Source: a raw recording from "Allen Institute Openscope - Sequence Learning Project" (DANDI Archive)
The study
Head-fixed mice on a running wheel passively watch three 2 s natural movie clips (A, B, C) while four visual cortical areas are imaged at two depths each. The project asks whether cortical neurons come to predict a learned sequence, and whether this is common to several areas.

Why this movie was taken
It is from the random-order part of a training session, after 500 repeats of A-B-C, 54 min in. Awake female mouse 677038, 102 days old, Cux2-CreERT2;Camk2a-tTA;Ai93 (GCaMP6f in upper-layer excitatory neurons; brighter when a cell fires). Two-photon imaging of anteromedial visual cortex (AM), 169 µm deep. Left: fluorescence. Right: same field as dF/F against each pixel's median in this clip, 0% black to +48% white; steadily active cells may look dark there. Flickering speckle is noise. 142 frames over 59.26 s, about 0.42 s apart, each averaging 4 raw frames; motion-corrected, smoothed; 1.2 µm per pixel. Onsets (s): A 0.8, 8.8, 14.8, 36.9, 58.9; B 12.8, 24.8, 30.9-34.9, 38.9-42.9, 52.9-56.9; C 4.8, 18.8, 22.8, 28.9, 44.9; grey 2.8, 6.8, 10.8, 16.8, 20.8, 26.9, 46.9-50.9 (ranges: every 2 s). Running: about 10 cm/s at 0-6 s, 2-3 at 21-27 s, 22 rising to 67 from 51 s; otherwise about 0.

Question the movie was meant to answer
Which cells change in brightness, when, and does this relate to the stimuli or running?

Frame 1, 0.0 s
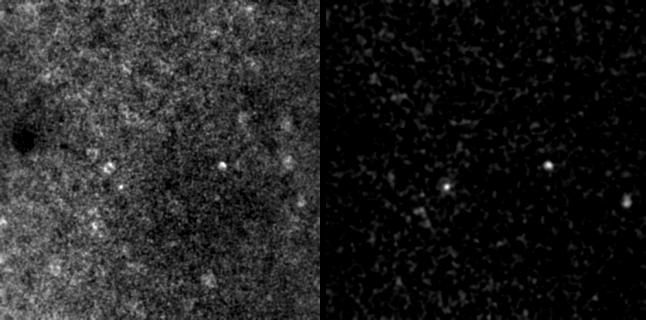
The tissue is upper layer 2/3 of AM, a higher visual area, where Cux2-lineage excitatory neurons carry GCaMP6f. When such a cell fires, calcium enters through voltage-gated channels, binds the sensor and raises its fluorescence within tens to hundreds of milliseconds; the signal then decays over several hundred milliseconds, so each frame reports recent spiking rather than single spikes. These neurons combine visual input with feedback and with locomotion and arousal signals, and in other work they usually fire sparsely. After 500 ordered A-B-C repeats, shuffling the clips separates responses to a clip itself from those that depend on its expected place in the sequence, with running as a competing explanation.

The mouse is running at about 10 cm/s, and clip A, which began 1.2 s before the recording, is on the screen; it will repeat at 0.8 s. The population is mostly quiet, with three sites clearly above their own median: a compact, soma-sized spot near the centre, a cell near the lateral edge of the field, and a smaller point that may be a process or the cap of a soma. The bright cell beside that point is dark in dF/F, so it is near its usual level. The round dark gap is probably a blood vessel. One frame cannot link the active sites to running or to clip A.

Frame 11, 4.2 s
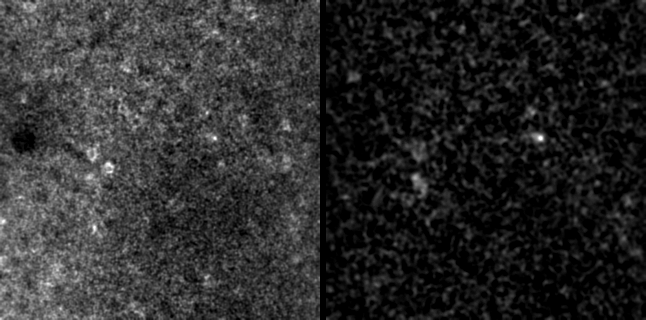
One neuron fires strongly partway through clip A, while those already active fall silent. This soma, about 100 µm from the vessel, is at baseline at 1.3 s, at the top of the dF/F range at 1.7 s, 0.9 s into A, and nearly gone by 2.1 s, as a short spike burst followed by calcium clearance and sensor decay would give. That delay is much longer than visual signals need to reach cortex, so a later feature of A could be the trigger, but one trial cannot exclude chance.

The lateral-edge cell, raised before this A began, reaches the top of the range by 0.8 s, holds it through 1.7 s, is faint by 2.1 s and gone by 2.9 s. This A's onset did not start it, though the preceding A or running could have. The central soma and the smaller point fade by 2.1 s.

During grey, a different compact site about 35 µm from the central soma rises from weak at 3.4 s to clear at 4.2 s, either as a response to the clip's end or spontaneously. Steady running cannot alone set these separate timings. Field-wide dF/F falls during A and rises in grey; screen light reaching the detector fits best, because the vessel interior, which holds no sensor, changes as much as the tissue.

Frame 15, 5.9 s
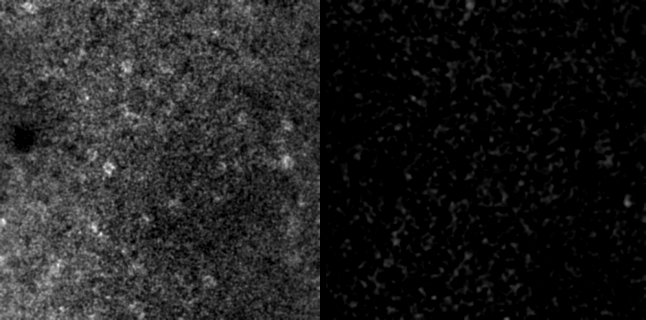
Sparse, brief firing passes between individual neurons around clip C's onset, without a broad population response. The lateral-edge neuron active around clip A jumps from barely raised at 4.2 s to the top of the dF/F range at 4.6 s, stays high through 5.5 s and is nearly gone by 5.9 s, suggesting a strong spike burst. Clip C starts at 4.8 s, so this burst probably began before C could drive it, though the averaging within each frame leaves the timing uncertain. Both of its bursts so far fall within the run. A ring-shaped soma at the field's edge, its nucleus free of sensor, lights up only at 5.0 s and has faded by 5.9 s, making it a better candidate for an onset response, but one trial cannot show selectivity.

The grey-period site declines as a neighbouring soma peaks at 4.6-5.0 s; both are nearly gone by 5.5 s. The overall dF/F drop at 5.9 s falls within C and probably reflects a darker moment of the clip reaching the detector as stray light, not quieter neurons.

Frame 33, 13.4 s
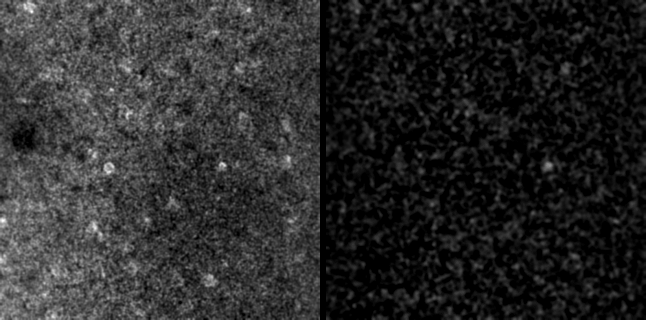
The neuron that fired during the first A fires again in the next one, at the same delay and now at rest. This soma, about 100 µm from the vessel, is at baseline at 9.2 s, at the top of the dF/F range at 9.7 s, 0.9 s into A, and back to baseline by 10.9 s. Two strong bursts at matching times, one during running and one without, suggest that a feature of A drives it and that locomotion is not needed, although two trials are few.

The ring-shaped edge soma that flared after C's onset is active again at 7.1-8.0 s, soon after C gave way to grey. By 10.9 s a different soma, beyond the vessel at the field's edge, is strongly active; grey began only 0.1 s earlier, so its firing more likely started late in A. An edge cell on the vessel side then fires in grey at 11.8 s and another soma at 12.6 s. The central soma is moderately active at 9.7 s, weaker at 10.9 s and clearer again at 13.4 s. Firing around both A and B argues against strict clip selectivity in that cell.

The diffuse dF/F lift at 13.4 s follows B's onset at rest, as expected of screen light rather than running.

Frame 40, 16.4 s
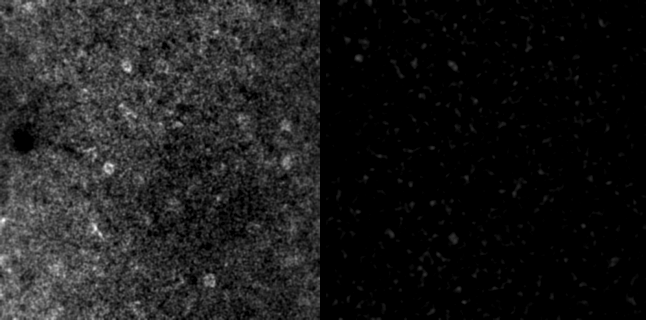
The A-responsive neuron fires for a third time as clip A returns, while the mouse stands still. It is quiet at 15.1 s, at the top of the dF/F range at 15.6 s, 0.8 s into A, and fades to a trace by 16.4 s, a fast rise and slower fall that fit a short burst followed by calcium clearance and sensor decay. It has now fired strongly about 0.8-0.9 s into each of three A's and stayed quiet through the intervening B, C and grey, so a response to something shown at that point in A is the simplest reading. It followed grey, another A and B in turn without failing, so the order of clips does not seem to matter much.

Before this, during B, the soma at the field's edge that fired at 10.9 s rises again, from weak at 13.4 s to strong at 13.9-14.3 s, and is silent by 15.1 s. It has fired near the end of A and midway through B, so it is less tied to one clip. The central soma fades over the same period.

Diffuse dF/F falls during A, as in both earlier A's. That repeatable course fits the clip's own changing brightness leaking into the detector.

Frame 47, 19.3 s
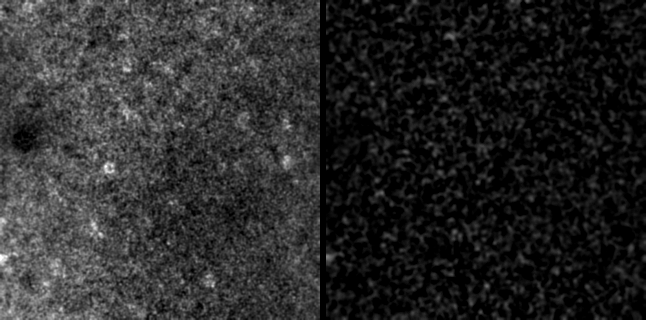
The neurons stay largely quiet as A gives way to grey and then C, with none of the strong bursts seen during the previous clips. A small site near the field's edge, beyond the vessel, rises weakly at 16.8 s, fades by 17.7 s and is faintly raised again at 18.9-19.3 s. That could be a few spikes around each screen change, but the signal is close to the noise. A soma cut off by the vessel-side edge also brightens modestly by 19.3 s, 0.5 s into C. The ring-shaped soma nearest the vessel remains bright without a clear dF/F rise, so it is near its usual level. C has run for only 0.5 s, so a later response remains possible.

Diffuse dF/F is steady through grey and steps up after C begins, all at rest, again as screen light would do; it says little about the neurons.

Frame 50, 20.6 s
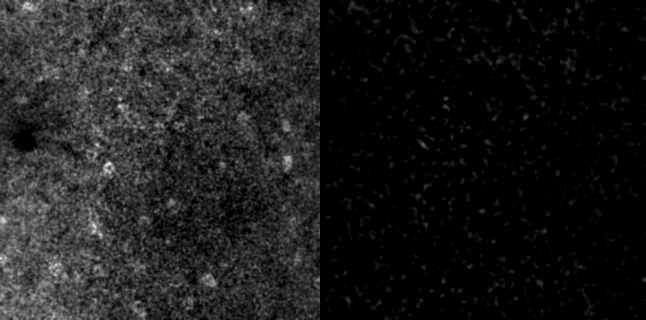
Clip C runs almost to its end without recruiting a clear ensemble, so the cells in this plane either stay near their usual firing or change too little to detect; in this mouse line even two-spike events are often missed (PMC8060029). The soma cut off by the vessel-side edge stays modestly raised at 19.8 s, 1.0 s into C, and is lost by 20.2 s, while the other small site near the edge fades. A few spikes followed by sensor decay would fit. The ring-shaped soma near the vessel stays bright without a dF/F rise. During the first C a ring-shaped edge soma lit up just after onset, but no comparable response appears here, so that one event is still weak evidence for a C response.

Diffuse dF/F falls sharply between 19.8 and 20.2 s, within C and at rest. It fell at about the same point in the first C, so a darkening of the clip itself is the likely cause.

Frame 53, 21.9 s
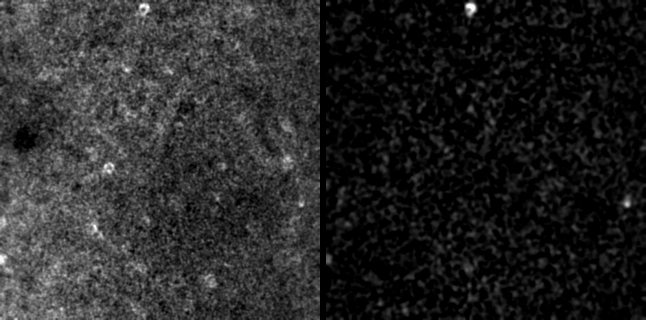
Three neurons fire in turn just after clip C gives way to grey at 20.8 s, ending the quiet stretch. The lateral-edge cell, undetectable since 5.9 s, is strongly active at 21.0 s, peaks at 21.4 s and is fading by 21.9 s, as expected of a short spike burst followed by calcium clearance. Its tapered signal may include the base of a dendrite. The soma cut off by the opposite, vessel-side edge is moderately raised at 21.4 s and weak by 21.9 s. The ring-shaped edge soma starts at 21.4 s and is still rising at 21.9 s, so it is probably still firing; it also fired when the first C gave way to grey.

The ring-shaped soma could therefore respond to C's end, but slow running (2-3 cm/s) begins at about 21 s. The lateral-edge cell has now fired only while the mouse runs, at 0-6 s and again here, and stayed silent through 15 s of rest, so locomotion or arousal may raise its excitability. The staggered onsets argue against one shared, immediate trigger.

Diffuse dF/F also rises by 21.0 s as the screen changes to grey, so it is no evidence for a running effect.

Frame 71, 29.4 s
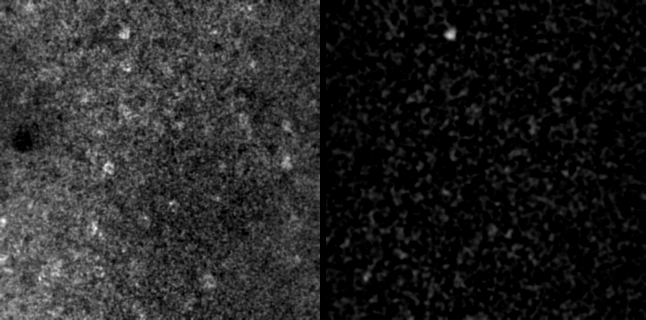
Clip C now recruits several neurons, and the lateral-edge cell keeps firing through the slow run. The soma cut off by the vessel-side edge reaches the dF/F ceiling at 23.5 s, 0.7 s into C, decays to 24.4 s and fires again around 25.2 s, early in B. It was modestly raised 0.5-1.0 s into the previous C but not during the first, so a C response is possible but variable. A lateral neuron builds from 23.5 s to a peak at 24.4 s.

The lateral-edge cell is quiet at 23.1 s, strongly active at 23.5-24.4 s, active again at 25.2 s and weakly at 26.9 s, then undetectable at 28.2 and 29.4 s, after the mouse stops. These bursts span C, B and the change to grey, and all its firing so far has been during running. Locomotion or arousal could be raising its excitability, with other inputs timing each burst.

At rest, a soma beside the ring-shaped cell nearest the vessel flares once in grey at 27.7 s, central sites rise modestly at 28.2-28.6 s, and a different soma is clear at 29.4 s, 0.5 s into C. It was at most weakly raised early in one earlier C, so a reliable response is unsupported.

Diffuse dF/F rises and falls within the run, following the clips and not the running.

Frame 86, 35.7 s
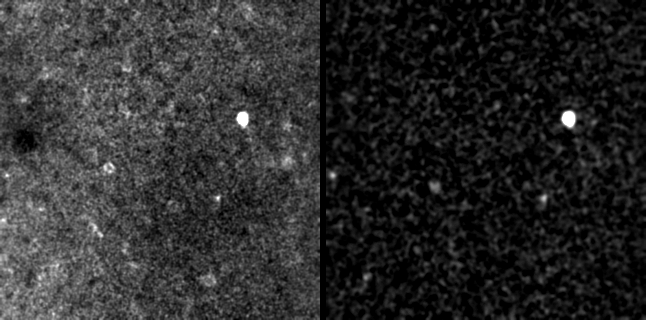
One neuron fires two strong bursts as clip B plays three times in a row at rest. This soma, opposite the vessel, is at baseline at 33.6 s and beyond the top of the dF/F range at 34.0-34.5 s, 1.1-1.6 s into the second B. It falls close to baseline by 34.9 s, is moderately active at 35.3 s and saturated again at 35.7 s, 0.8 s into the third B, so it fired anew. It was silent in all earlier B's, including the first of this run, so B alone does not drive it. Repetition violates the trained A-B-C order, but a surprise signal is only a guess; chance firing could do the same.

A compact site about 50 µm from the vessel is bright at 33.6 s and raised again at 35.7 s, 0.7-0.8 s into the second and third B, but was not clear in the first.

The soma cut off by the vessel-side edge flares at 29.8 s, 0.9 s into C, and is quiet by 31.1 s. It has now risen in three C's in a row, which strengthens a C link, though it has also fired at other times. The lateral-edge cell is active at 34.9 s, its first burst at rest, which weakens its link to running. Two other small sites rise by 35.7 s.

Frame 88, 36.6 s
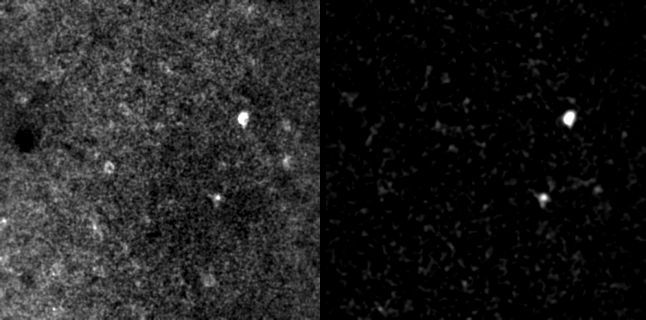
The strongly active soma keeps its calcium high through most of the third B, saturated from 35.7 to 36.6 s. A single brief burst of GCaMP6f signal would usually have begun to fall by now, as it did within one frame after its burst in the second B, so continued spiking is likely. Its saturated area shrinks slightly by 36.6 s, so firing may be easing, though clipping hides its true peak and decay. The two bursts differ in timing, starting over 1 s into the second B but within 0.5 s of the third's onset, so it does not follow one fixed point in the clip.

A second small neuron, weakly raised at 35.7 s and lost at 36.1 s, is clearly active at 36.6 s, late in B. Short extensions around its bright centre suggest the bases of dendrites. This is probably a new burst at rest. The diffuse signal falls as B nears its end, as it does in the other B's, so it need not mean any change in the neurons.

The other weak sites at 35.7 s are gone by 36.1 s, so they were brief or close to noise.

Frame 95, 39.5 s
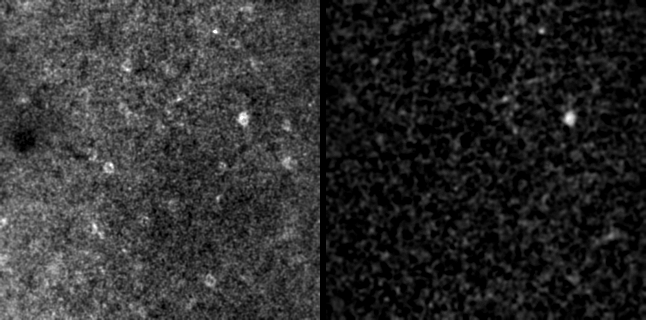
The A-responsive neuron fires in its fourth A of this recording, again at rest. This soma, about 100 µm from the vessel, rises at 37.4 s, 0.5 s into A, peaks at 37.8 s, 0.9 s in, and is silent by 38.7 s. It has fired in every A so far, reaching its peak about 0.8-0.9 s in each time, and not strongly at any other time, so a response to a feature of A is now well supported.

The soma that dominated the repeated B's stops as A begins: still at the top of the dF/F range at 37.0 s, it is nearly gone by 37.4 s. Because calcium and sensor can clear within about one frame, its saturation of over 1 s very probably needed continued firing. Only weak signal remains during A and none is clear at 39.1 s, before it brightens again at 39.5 s, 0.6 s into B. This favours some B-related drive, but its silence during earlier B's means history or chance still matters.

The lateral-edge cell is moderately active at 37.8 s, again at rest, and the soma cut off by the vessel-side edge flares at 38.7 s, late in A, so it is not confined to C. The second neuron's burst is over by 37.0 s.

Diffuse dF/F rises at 39.5 s with B's start, but the soma also stands out above its surroundings.

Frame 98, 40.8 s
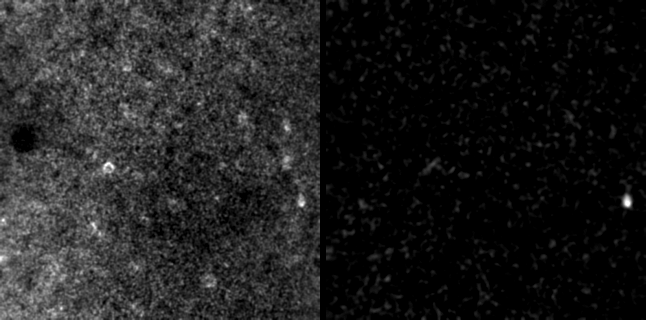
The strongly active soma fires a short burst midway through clip B, then stops before the clip ends. It rises beyond the top of the dF/F range by 39.9 s, 1.0 s into B, is weaker at 40.3 s and near baseline by 40.8 s. This fast clearance contrasts with its saturation of about 1 s in the third of the repeated B's, where it was still high 1.7 s in. A feature of B could help drive it, but the different timing and duration argue against a fixed response, leaving history, internal state or chance as contributors.

The compact site near the vessel that rose in the second and third repeated B's shows nothing in this B, which follows A.

The lateral-edge cell, undetectable at 40.3 s, is at the top of the range by 40.8 s, just before the next B begins, so that onset probably did not trigger it. It sits at the same site as the cell that recurred during running, so this strong burst at rest further weakens that link.

Diffuse dF/F drops at 40.8 s as B ends, the same course as in earlier B's, so changing screen light is the likely cause.

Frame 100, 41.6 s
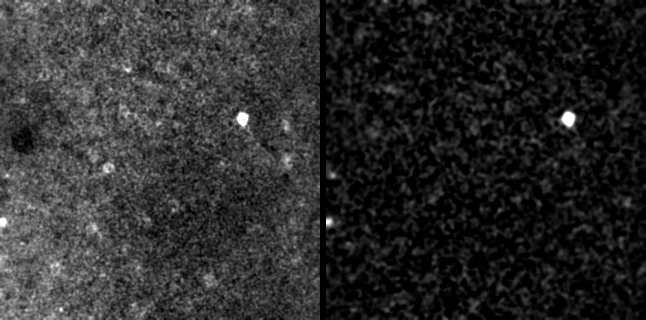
The soma opposite the vessel fires again as B immediately repeats. It is at baseline at 40.8 s, clearly active as a ring around its sensor-poor nucleus at 41.2 s, 0.3 s into B, and beyond the top of the dF/F range by 41.6 s. The continued rise suggests that spikes are still adding calcium. It sits at the same site as the cell active in the previous B's, and its return in another B after the quieter A strengthens the case for B-related drive. Its earlier timing this time and its silence in the first B's still leave room for history, internal state or chance.

The compact site near the vessel also rises at 41.6 s, 0.7 s into B, matching its timing in the second and third B of the earlier run. Each of these B's directly followed another B.

The lateral-edge cell stays high at 41.2 s but is almost gone by 41.6 s, so its burst crossed the clip boundary and then cleared quickly. A different vessel-side edge cell, last active in grey at 11.8 s, becomes active by 41.2 s and remains so. All this occurs at rest. Diffuse dF/F rises early in B as before, which cannot explain so local and strong a rise in the soma.

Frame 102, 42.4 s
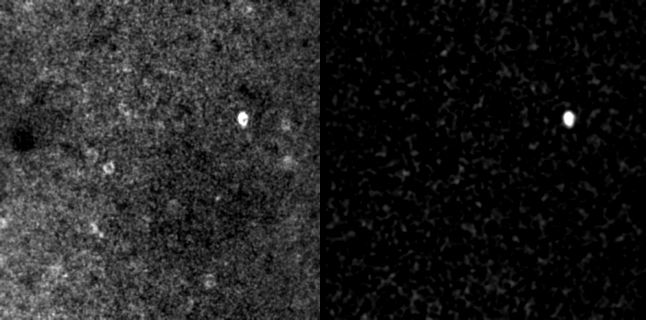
The strongly active soma stays above the dF/F ceiling through 42.4 s, 1.5 s into this B, while the rest of the plane falls almost silent. It cleared within a frame or two after its burst in the previous B, so more than 0.8 s at the ceiling probably means it is still firing, though clipping could hide the early decay of a very large transient. In raw fluorescence its sensor-poor nucleus is visible again by 42.4 s and the bright area is smaller, so calcium is probably past its peak. Its sustained activity recalls the third of the earlier repeated B's, which strengthens a link to B or its repetition. The changing timing still allows history or internal state to contribute.

The vessel-side edge cell is back to baseline by 42.0 s, so B does not hold both cells active together. Diffuse dF/F declines later in B, as in previous B's, and so carries no clear message about the neurons.

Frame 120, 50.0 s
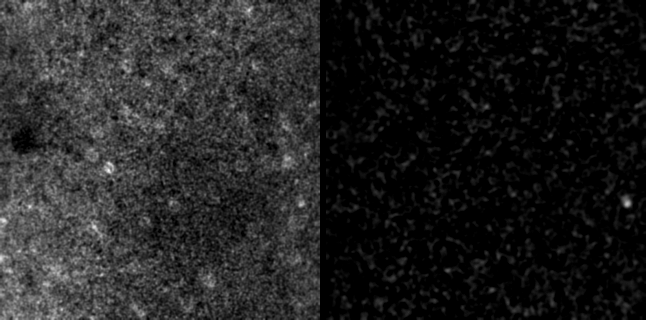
The strongly active soma stops as B repeats a third time, and firing moves to other neurons. It falls close to baseline by 42.9 s, when the third B begins, and stays silent in every later frame, so further repetition does not hold it on; adaptation, internal state or chance could explain this. The compact site near the vessel does rise, at 43.7 s, 0.8 s into this B, its usual time.

At 44.6 s, late in B, a soma bordering the vessel fires with a thin dendrite lit, together with the A-responsive neuron. That is this neuron's only clear burst outside A, and it is weaker than those in A. The lateral-edge cell is strongly active at 45.0 s, as C begins.

The soma cut off by the vessel-side edge then fires strongly in C: it rises at 45.4 s, 0.5 s in, and is saturated at 45.8-46.7 s, with dendrites visible at 45.8 s. It has responded in four C's in a row, although it bursts again at 47.9 s in grey. An edge soma beyond the vessel also peaks at 45.8 s.

The plane is nearly quiet in grey until the lateral-edge cell fires at 50.0 s, about 1 s before running. Movement itself did not trigger this, though rising arousal before the run could have; spontaneous firing is equally plausible.

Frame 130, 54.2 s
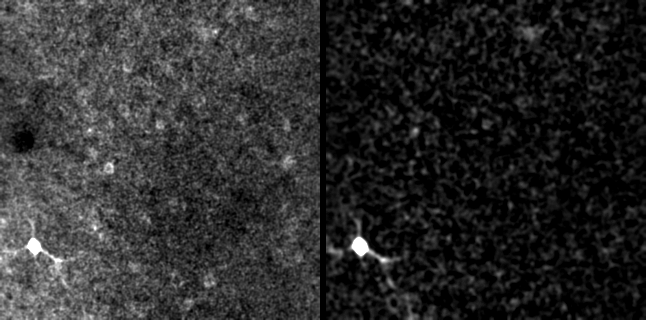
As the mouse starts to run fast, firing spreads to more neurons, beginning in grey before clip B and led by one exceptionally strong cell. Four modest sites rise together at 51.7 s. Two brighter sites are active at 52.5 s and still at 53.0 s, and B starts only at 52.9 s, so B did not start them; running or arousal is a better candidate, though this is one bout.

The vessel-side soma also begins to rise at 52.5 s and is far above the dF/F ceiling at 53.0 s, with dendrites lit too, probably because back-propagating spikes open calcium channels along them. About eight sites are up in that frame. The dendrites dim by 53.4 s while the soma stays saturated, then brighten further out by 54.2 s, suggesting renewed firing. The plane stays well aligned through the run, so a large shift did not create this signal, though a small focus change could still affect thin dendrites. Most of the other sites are gone by 53.4 s and the brightest by 54.2 s.

The lateral-edge cell peaks at 50.4 s, is nearly silent by 51.3 s and stays so during the fastest running, so faster running does not simply drive it.

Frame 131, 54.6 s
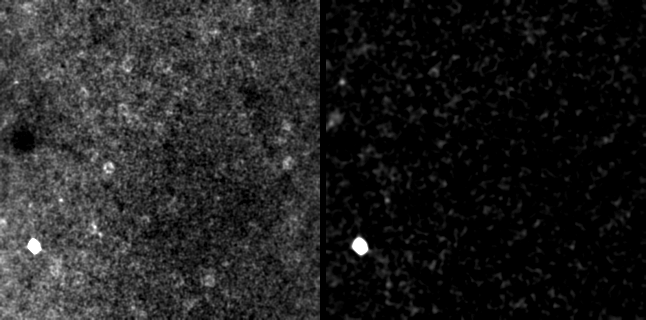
The exceptionally active neuron keeps its soma far above the dF/F ceiling 1.7 s into B, while its dendrites lose most of their signal within one frame. Calcium usually clears faster from thin dendrites, whose membrane pumps serve a small volume, so back-propagating spikes may have paused while the soma is still clearing its load. The soma's saturated area hardly shrinks, but clipping hides any early decay, so continued firing remains possible.

A small focus shift could also hide thin dendrites, but nothing else in the plane moves or blurs as they dim. The drop in diffuse dF/F comes late in B, as in earlier B's, and fits changing screen light, so it is not evidence for a shift.

The rest of the plane stays nearly silent. A small site raised at 54.2 s is lost, and only weak signals near the vessel-side edge appear. Fast running and B both continue, so neither sustains the brief shared activation seen at 53.0 s.

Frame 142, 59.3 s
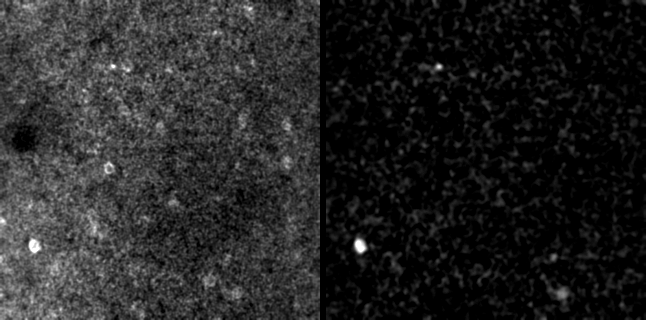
The exceptionally active neuron keeps its calcium high across two B's, then clears during a third and fires again at about the time A begins. Its soma is saturated until 57.2 s, shrinks with its sensor-poor nucleus visible by 58.0 s and is much weaker at 58.4 s, 1.5 s into the third B. After over 4 s, this long plateau very probably needed repeated firing, though clipping hides individual bursts. It dims while B and fast running both continue, so neither simply holds it on. It has already recovered by 58.8 s, probably too early for A, which starts at 58.9 s, to have driven it.

Other neurons take brief turns. A cell above the vessel-side edge flares at 55.1 s, and a compact site about 50 µm from the dominant soma is bright at 57.6-58.0 s and gone by 59.3 s. A soma on the opposite side, active at 52.5-53.0 s, returns at 58.8 s along with one further site. Several of these cells were detectable only in this fast run.

No soma opposite the vessel is active during these B's, further weakening its B-related link. The A-responsive neuron is still quiet at 59.3 s, but A has run for only 0.4 s. It fired in all four complete A's, so at least one cell followed a clip reliably; most others fired irregularly.

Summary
Cux2-lineage upper-layer excitatory neurons in AM signal through brief spike bursts. Each burst lets in calcium, which brightens GCaMP6f until calcium is cleared and the sensor decays. Firing stayed sparse: usually a few neurons were active while most showed no detectable change. One soma about 100 µm from the vessel fired during every complete clip A, peaking 0.8-0.9 s in (1.7, 9.7, 15.6 and 37.8 s). A soma cut off by the vessel-side edge rose in four of five C's. Others took turns less predictably, with a quiet stretch at 16-21 s. A soma opposite the vessel was saturated in four B's at rest (34.0-34.5, 35.7-37.0, 39.9 and 41.6-42.4 s), falling close to baseline between the first two bursts, and was silent afterwards.

As fast running began, more neurons fired, some before B came on. A vessel-side soma rose from 52.5 s, stayed saturated from 53.0 to 57.2 s, weakened by 58.4 s and was active again at 58.8 s. Such plateaus very probably needed repeated spiking. Inputs were not imaged, so what drove each burst is unknown.

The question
The movie answers this partly. One neuron clearly relates to a stimulus: it fired in four of four complete A's, running or at rest and after different stimuli, and only once, more weakly, elsewhere (44.6 s). Chance is unlikely when clip labels are shuffled. In a recording of the same field ten days earlier it also rose only during A, in about three of six. A feature of A, not its place in the sequence, is the simplest cause.

The edge soma favours C but also fired at other times. The soma opposite the vessel fired in only four of eleven B's. More sites were active during running than at rest (about 2.3 against 1.0 per frame), but there were only three bouts, with different clips. The lateral-edge cell was silent at rest from 6 to 21 s and active in both slower bouts, yet it later fired at rest and was silent in the fastest run. Nothing here establishes prediction.

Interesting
1. The A neuron's bursts kept nearly the same time within the clip. In V1, neurons also respond to natural movies in brief episodes that are precise in time but vary in strength over weeks (PMC8397750). Confidence is high that it follows A here, moderate that it kept this preference over ten days. Test it across all A trials, ordered and shuffled.

2. A compact site about 50 µm from the vessel rose 0.7-0.8 s into four B's, each directly following another B at rest; the soma opposite the vessel was also most sustained in repeated B's. Build-up or a violated order could explain this. Confidence is low: both were noticed afterwards, and neither responded to the repeated B's during fast running. Compare BB, AA and CC with ordered B across the session.

3. The vessel-side neuron's dendrites lit at 53.0 s, dimmed, brightened at 54.2 s and lost most of their signal by 54.6 s while its soma stayed saturated. Back-propagating spikes with faster dendritic clearance could explain this. The plane stayed aligned, but a small focus change is possible. Confidence is moderate that dendrites lit, low on mechanism. Use fast volumetric imaging with a structural marker.

4. Diffuse dF/F followed the clips, with a repeatable course for each and little change in grey. It was about equally large in bright and dim tissue and in the vessel, which holds no sensor, and a V1 recording from this mouse showed a similar pattern. Screen light reaching the detector is the likely cause, with high confidence, so this signal should not be read as neuropil or focus. Test with the laser off.

